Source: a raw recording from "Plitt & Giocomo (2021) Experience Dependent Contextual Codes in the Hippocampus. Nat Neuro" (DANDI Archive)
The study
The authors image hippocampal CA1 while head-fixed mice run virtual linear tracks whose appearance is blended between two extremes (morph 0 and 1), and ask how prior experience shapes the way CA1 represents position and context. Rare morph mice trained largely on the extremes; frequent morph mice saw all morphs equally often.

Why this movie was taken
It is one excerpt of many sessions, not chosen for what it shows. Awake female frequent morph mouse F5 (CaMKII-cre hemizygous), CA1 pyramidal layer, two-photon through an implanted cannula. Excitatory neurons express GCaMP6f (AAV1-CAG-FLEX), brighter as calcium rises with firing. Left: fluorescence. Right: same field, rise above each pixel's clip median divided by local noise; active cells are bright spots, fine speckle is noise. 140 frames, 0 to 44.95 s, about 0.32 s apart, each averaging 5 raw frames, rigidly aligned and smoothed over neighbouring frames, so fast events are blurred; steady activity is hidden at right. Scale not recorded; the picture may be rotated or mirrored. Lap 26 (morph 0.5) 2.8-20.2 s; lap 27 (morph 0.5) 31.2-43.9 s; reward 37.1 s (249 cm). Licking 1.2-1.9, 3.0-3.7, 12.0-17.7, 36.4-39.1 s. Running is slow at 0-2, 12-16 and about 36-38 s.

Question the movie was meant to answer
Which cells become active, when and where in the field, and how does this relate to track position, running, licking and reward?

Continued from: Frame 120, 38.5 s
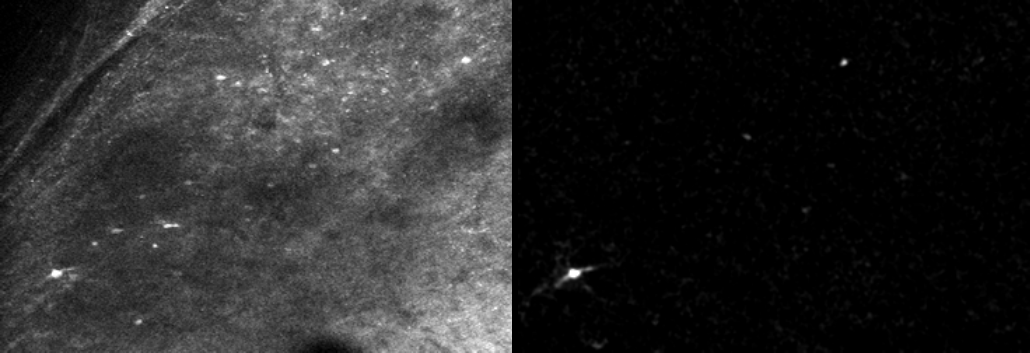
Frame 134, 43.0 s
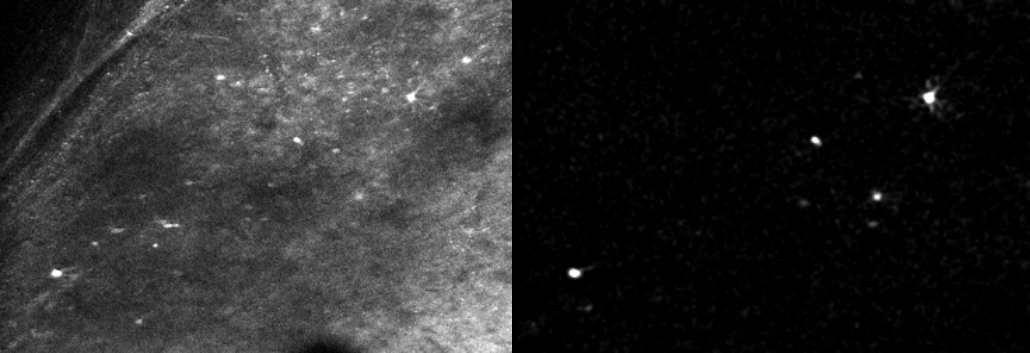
CA1 lets its reward-zone activity wind down as licking ends at 39.1 s, then recruits a late-lap set that is not the one seen near the end of lap 26. The lower-left cell's dendrites light most strongly at 39.1 s, then dim and retract to a single short process. Its soma still looks bright at 43.0 s, but it is at the display ceiling; unsaturated signal around it falls to about half by 42 s. That is slower than this cell's decline after 9.4 s, so some continued firing is likely, though slow clearance from a very large calcium load could contribute. In lap 26 it was also active from about 225 cm almost to the track's end, with a lull near 300 cm, so a broad field is possible, alongside a reward-triggered burst.

The top cell fires again by 39.1 s and fades by 40.7 s. A far-side cell appears by 39.8 s and is gone by 42.4 s; it is the upper of the two that opened the far-side burst at 23.9 s between laps.

A central cell then lights by 41.7 s and a cell near the top on the far side fires intensely by 43.0 s, its dendrites lit, with a third below. The central cell is the last far-side burster of 25.2 s, so part of the between-lap group can also fire on the track. The other two sites were dark or nearly so at the end of lap 26. A late-lap cell in the same general region is therefore not evidence of a repeated sequence.

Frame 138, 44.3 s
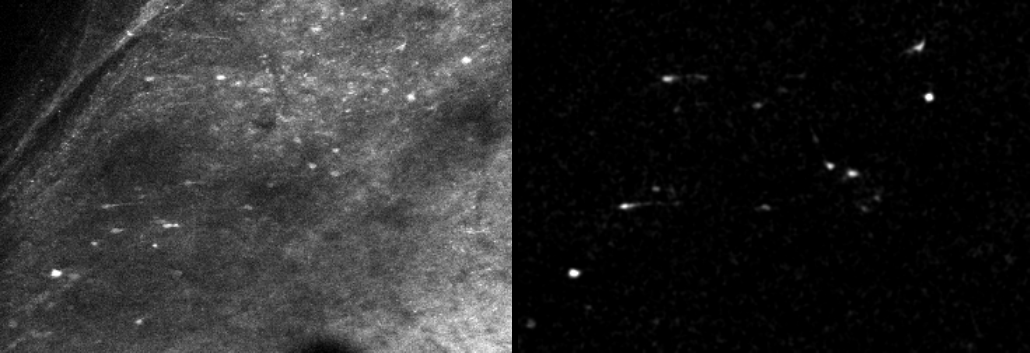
CA1 swaps its late-lap set for a scattered group as lap 27 ends at 43.9 s, and three of its members also marked the end of lap 26. The far-side cell of 43.0 s loses most of its dendritic signal by 43.7 s, while its soma is still bright at 44.3 s, fitting faster calcium clearance from thin branches once bursting stops. The central cell is faint by 44.0 s, and the third cell follows.

Five replacements are clear by 44.3 s: an upper-left and a mid-left cell, each with a long lit process, a branched cell near the top, and two central neighbours. The branched cell is the far-side cell that fired with two processes at 19.7 s, and the upper-left and mid-left cells are those that lit at 20.0 and 20.4 s. The shared order is compressed from about 1 s to within a frame or two while the mouse runs about twice as fast, which suits coding of the track's end or the change of scene better than a fixed time course. Anticipation or speed could still contribute.

The left central neighbour is faintly detectable at 43.7 s, before the boundary. It is the third trio cell from around the start of lap 26, so it is not specific to the track's end. The lower-left soma is still bright but fading.

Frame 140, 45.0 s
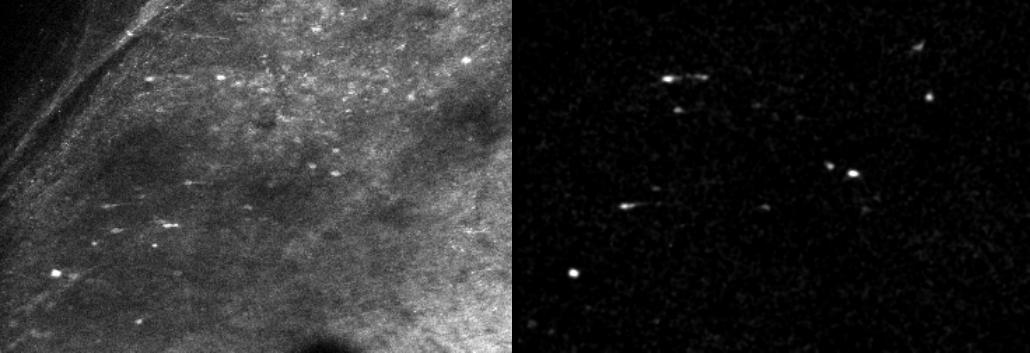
CA1 lets the group recruited around the end of lap 27 diverge, so a near-common onset does not mean equal firing durations. The upper-left cell and its long process brighten through 44.6-45.0 s, and the right of the two central neighbours intensifies by 44.6 s and holds, so both probably keep firing. The left neighbour and the branched top cell dim, and the far-side soma fades, as expected once bursts end. A cell just below the upper-left one becomes clear by 44.6 s, and the mid-left cell changes little. The lower-left soma still looks bright almost six seconds after licking, but its unsaturated surround has fallen to about a quarter of its peak, so slow clearance explains part of this persistence.

The upper-left cell's rise past the boundary repeats lap 26, when it brightened until about 0.5 s after the end. The cell just below it also lit then, at about 20.7 s. With the branched and mid-left cells, at least four neurons now recur at the end of both laps, the clearest recurrence here. Two laps at one morph cannot separate position from scene change, anticipation or speed, nor test remapping, and a single listed reward cannot establish reward coding.

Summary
CA1 pyramidal cells combine position, context and behavioural inputs under strong inhibition, so only a few fire together. GCaMP6f reports their bursts through calcium. Scattered cells hand activity on through lap 26: an upper-middle group starts (1.0-2.8 s), followed by lower-left and other cells (2.9-11.0 s). As the mouse slows and licks, one of the first trio fires again (from 12.0 s), a lower-left cell fires strongly (14.6 s), and a scattered group lights briefly (15.2-16.5 s). Late-lap cells follow (17.1-20.0 s). In the gap, the population goes nearly quiet, then far-side cells light together (23.3-25.2 s) and lower-left cells from lap 26 light twice more (27.2, 30.7 s). Lap 27 brings a cell that also opened lap 26 (31.4 s), other early cells (32.7-34.3 s), mid-field cells (36.2 s) and, after reward at 37.1 s, a lower-left cell with lit dendrites (38.5-39.1 s). A new late set (41.7-43.0 s) gives way to a group shared with the end of lap 26 (44.0-45.0 s).

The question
Partly answered. Cells fire as scattered spots rather than a spreading wave. The clearest recurrence is at the track's ends: one bottom cell switches on within about 0.2 s of both lap starts, and four cells light around both lap ends (19.4-20.7 s, 44.0-45.0 s). More broadly, activity across sites is correlated between the first halves of the laps (0.33) and between the second halves (0.31), but near zero between mismatched halves. The match is coarse: some early cells shift along the track, and the cells at 43.0 s differ from those at 19.7 s. Licking and slowing occurred at about 310-385 cm in lap 26 but 235-257 cm in lap 27. The trio cell active throughout the first episode stayed dark in lap 27, both around licking and reward and at the matching positions, so neither account explains it. The lower-left cell fired around licking in both laps, but also near 225 cm before licking in lap 26, so reward is not required and a broad field is possible. In other work some CA1 cells follow distance from reward while others follow the track (PMC12229899). Two laps cannot separate position, scene change, speed, licking, reward and anticipation.

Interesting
1. Dendritic signal often fades before the soma (1.0-1.9, 20.0-20.7, 39.1-43.0 s). Bursts may invade dendrites only while strong, or thin branches may clear calcium faster. I am confident of the pattern, not the cause. Faster dendritic imaging with somatic voltage recording would separate them.

2. The lower-left cell looks bright for almost six seconds after licking ends, but its soma is saturated and the unsaturated signal around it falls by half in about 2.5 s. Its earlier burst halved in about 1.6 s, so some continued firing is likely, though slower clearance from a larger load could contribute. Unsaturated imaging with spike recording, while moving or omitting reward over many laps, would test this.

3. Far-side cells light nearly together between laps (23.3-24.6 s) while the mouse runs fast, and stop at different times. The surrounding tissue stays steady, so a focal shift is unlikely; shared input could recruit a local ensemble. Two of these cells fire again late in lap 27, and cells from early lap 26 also return in the gap, so these neurons are not tied to one track position. Confidence is high for co-activity and low for mechanism. Field-potential recording over many gaps would test whether the group is a repeated network event.

